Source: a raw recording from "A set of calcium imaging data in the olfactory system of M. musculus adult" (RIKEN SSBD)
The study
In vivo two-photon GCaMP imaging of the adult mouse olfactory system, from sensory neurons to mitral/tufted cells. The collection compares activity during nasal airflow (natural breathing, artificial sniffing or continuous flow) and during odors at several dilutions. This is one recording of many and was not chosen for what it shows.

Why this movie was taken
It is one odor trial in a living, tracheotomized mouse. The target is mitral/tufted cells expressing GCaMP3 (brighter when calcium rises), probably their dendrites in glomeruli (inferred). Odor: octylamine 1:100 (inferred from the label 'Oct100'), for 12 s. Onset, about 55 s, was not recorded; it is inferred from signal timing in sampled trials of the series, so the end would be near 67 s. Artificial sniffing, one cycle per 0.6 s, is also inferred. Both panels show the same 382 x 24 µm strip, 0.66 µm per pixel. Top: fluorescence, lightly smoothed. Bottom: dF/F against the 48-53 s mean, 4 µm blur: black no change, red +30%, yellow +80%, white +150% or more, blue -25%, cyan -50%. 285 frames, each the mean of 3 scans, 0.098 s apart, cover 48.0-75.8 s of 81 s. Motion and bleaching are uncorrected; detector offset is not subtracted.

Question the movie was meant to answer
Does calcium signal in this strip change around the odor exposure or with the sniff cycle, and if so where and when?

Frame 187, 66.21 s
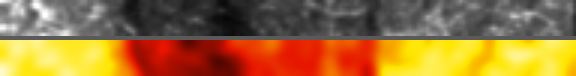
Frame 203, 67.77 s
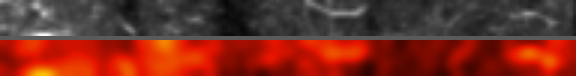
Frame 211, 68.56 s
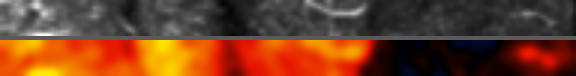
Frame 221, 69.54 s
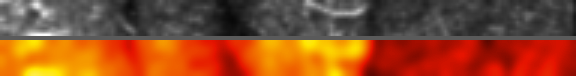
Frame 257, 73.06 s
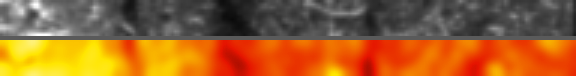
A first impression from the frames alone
The most strongly driven territory loses its airflow response after odor, then regains it larger than before. Seen: contrast across the border reverses. At 68.56 s the second group is near baseline while everything on the other side is 40-60% up; it pulses weakly near 68.95 s, then climbs to peaks near 50% by 73 s, against about 2-4% before odor. Known: many olfactory sensory neurons respond to mechanical flow through the same cAMP cascade as odor. Inference: odor adaptation may cross over to the airflow response in the sensory neurons, so the group driven hardest becomes briefly deaf to plain air. Postsynaptic inhibition, transmitter depletion or a calcium-activated afterhyperpolarization are alternatives.

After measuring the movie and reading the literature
Strongest odor responder quiets first, rebounds after odor
In three of three repeat trials on one strip of mouse olfactory bulb, the patch that answered a strong odor most vigorously fell to about its resting level just after the odor while its neighbours stayed raised, and then its sniff-rhythm pulses grew over several seconds to more than twice their pre-odor size, as the neighbours' pulses also grew, mostly by less.

What could not be tested comes first: there is no airflow trace, odor trace, sensory-axon movie, air-only trial or dose series. The cause is therefore open, and so is the question whether the post-odor pulses are responses to airflow at all. Everything below is three trials of one field.

D, the territory beyond the sharp border, is the most strongly driven by octylamine in 3 of 3 trials (peak dF/F 1.8-2.1) and fades to 35-46% of its early level while the odor is on. After odor end the ranking flips in 3 of 3: around 68.1-69.3 s D is at 0.10, -0.03 and 0.03, the others at 0.45-0.79, and every one of 18 D tiles lies below every tile elsewhere. At the first post-odor beat A and C rise by 0.26-0.33 and D by only 0.009-0.031. D then regrows over several seconds to pulses of 0.24-0.26, against 0.05-0.10 before odor. Motion, saturation and repeated frames do not explain this.

Four results narrow the reader's account. D's early pulses fall below the whole pre-odor range in 2 of 3 trials, not in FOV3_2. A and C also miss a beat near 67.6 s in 3 of 3, so a skipped or shifted sniff at valve switching may contribute, and D's own deficit is about one extra beat. Larger pulses afterwards are strip-wide (A 1.7-2.7, C 2.4-2.5, D 2.4-5.5 fold), and in FOV3_1 D gains no more than C. Post-odor pulses seem to come later in the sniff cycle than pre-odor ones, but the size depends on the assumed frequency and in A the sign flips at 1.650 Hz.

The best account (inferred, about 45%) is adaptation of D's strongly driven input, then recovery on a strip-wide post-odor elevation. Two findings count against it: D's pulses grew during odor while its mean fell, and recovery takes seconds, against minutes in the nearest opened paper, PMC4585128. Bulb inhibition or afterhyperpolarization in D remains possible, although PMC8059884 found that suppressed M/T calcium mostly mirrors suppressed input. Odor-to-airflow cross-adaptation is plausible from the shared cAMP cascade (PMC7198493) but untested.

What is left as new is the sequence itself: ranking reversal, one extra missed beat, regrowth above pre-odor size. The likely source, Iwata et al. 2017, could not be opened and may already plot these traces (Fig. 5 / S5). The deciding test is sensory-axon imaging in the same glomerulus with recorded airflow and an odor monitor.

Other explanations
1. Postsynaptic or circuit suppression of D (inhibition, afterhyperpolarization): about 25%. For: B rises around odor end as D falls; one process in D stays bright; FOV3_1 dips below baseline in 4 of 6 D tiles. Against: PMC8059884 found suppressive M/T calcium responses nearly always matched by suppressed glutamate. Untested here.
2. A skipped or re-timed artificial sniff at valve switching: about 40% that it contributes, under 10% that it explains all. For: A and C miss one beat in 3 of 3 trials and the restart is about a quarter cycle late. Against as sole cause: at the next beat A and C rise 0.26-0.33 and D 0.009-0.031, and the timing jump is smaller in C than in A or D.
3. Residual odor alone, without adaptation: about 10%. Against: D is driven most yet is lowest after odor, and B ends higher after odor than during it, in 3 of 3 trials.
4. GCaMP3 decay only: under 5%; it explains the fall, not the missing beat or regrowth.
5. Motion, focus, bleaching, clipping: under 3%.
Percentages overlap because causes can combine.

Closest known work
NEAREST, PMC4585128 (passages opened): 30 s of odor habituates M/T glomerular GCaMP2 responses to the same and related odors, recovery by 6 min, olfactory-nerve stimulation unaffected, so peripheral. Same: reduced M/T glomerular response after odor. Left as new here: a reversal of territory ranking in the first seconds, one extra missed sniff beat in the strongest territory, and regrowth above pre-odor size.
PMC8059884 (passages opened): glutamate input and M/T calcium adapt or are suppressed together, more adaptation at the highest dose; cites Lecoq et al. 2009 (not opened). Differs: passages read concern the odor period.
PMC7198493 (passages opened): airflow and odor share cAMP signalling in sensory neurons; OMP-knockout neurons are silenced by mechanical stimulation. Closest to the reader's mechanism. Differs: knockouts, no test of airflow response after odor in a glomerulus in the passages read.
PMC13116878 (passages opened): basal glomerular activity map; cites Iwata 2017 for airflow-responsive mitral dendrites in 80% of glomeruli.
PMC3578271 (passages opened): OFF and inhibited glomerular responses are known (like B).
PMC3610170 (passages opened): apparent offset responses can come from sniff changes.
Patterson et al. 2013 (odor afterimage) is recalled, not opened: a lead only.

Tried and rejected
- Residual odor as sole cause: rejected, the post-odor ranking is not the odor ranking in 3 of 3 trials.
- Motion, focus, saturation, duplicated frames: rejected.
- The bright process in D driving the result: rejected; the low level and weak early pulses hold across the 6 D tiles.
- Pulse size as noise: rejected for the pre-odor D fit (0.046 / 0.101 / about 0.07 against a floor of about 0.01). The earliest post-odor D pulses (0.027-0.045) are near the 95th percentile of the floor (0.020-0.027), so their exact size is uncertain.
- Pre-to-post timing shift as a frequency error: NOT rejected for A, where the sign flips at 1.650 Hz; my first draft tested only 1.655-1.667 Hz. Best fits are 1.656-1.660 Hz. Hardware re-timing is not rejected.
- Processing: each sample is 3 scans averaged over 0.098 s, about 6 per sniff, so single-peak times are coarse, but averaging cannot reverse the ranking. Unsubtracted offset and the 5 s baseline scale dF/F between territories; pulse ratios within a territory do not depend on that scale, and the reversal appears in both panels. The excerpt ends at 75.8 s, so the return to rest is not seen.
- Blue decoding was approximate, so gray was used near and below baseline. FOV3_2 output cut off in checks was recomputed in checks.

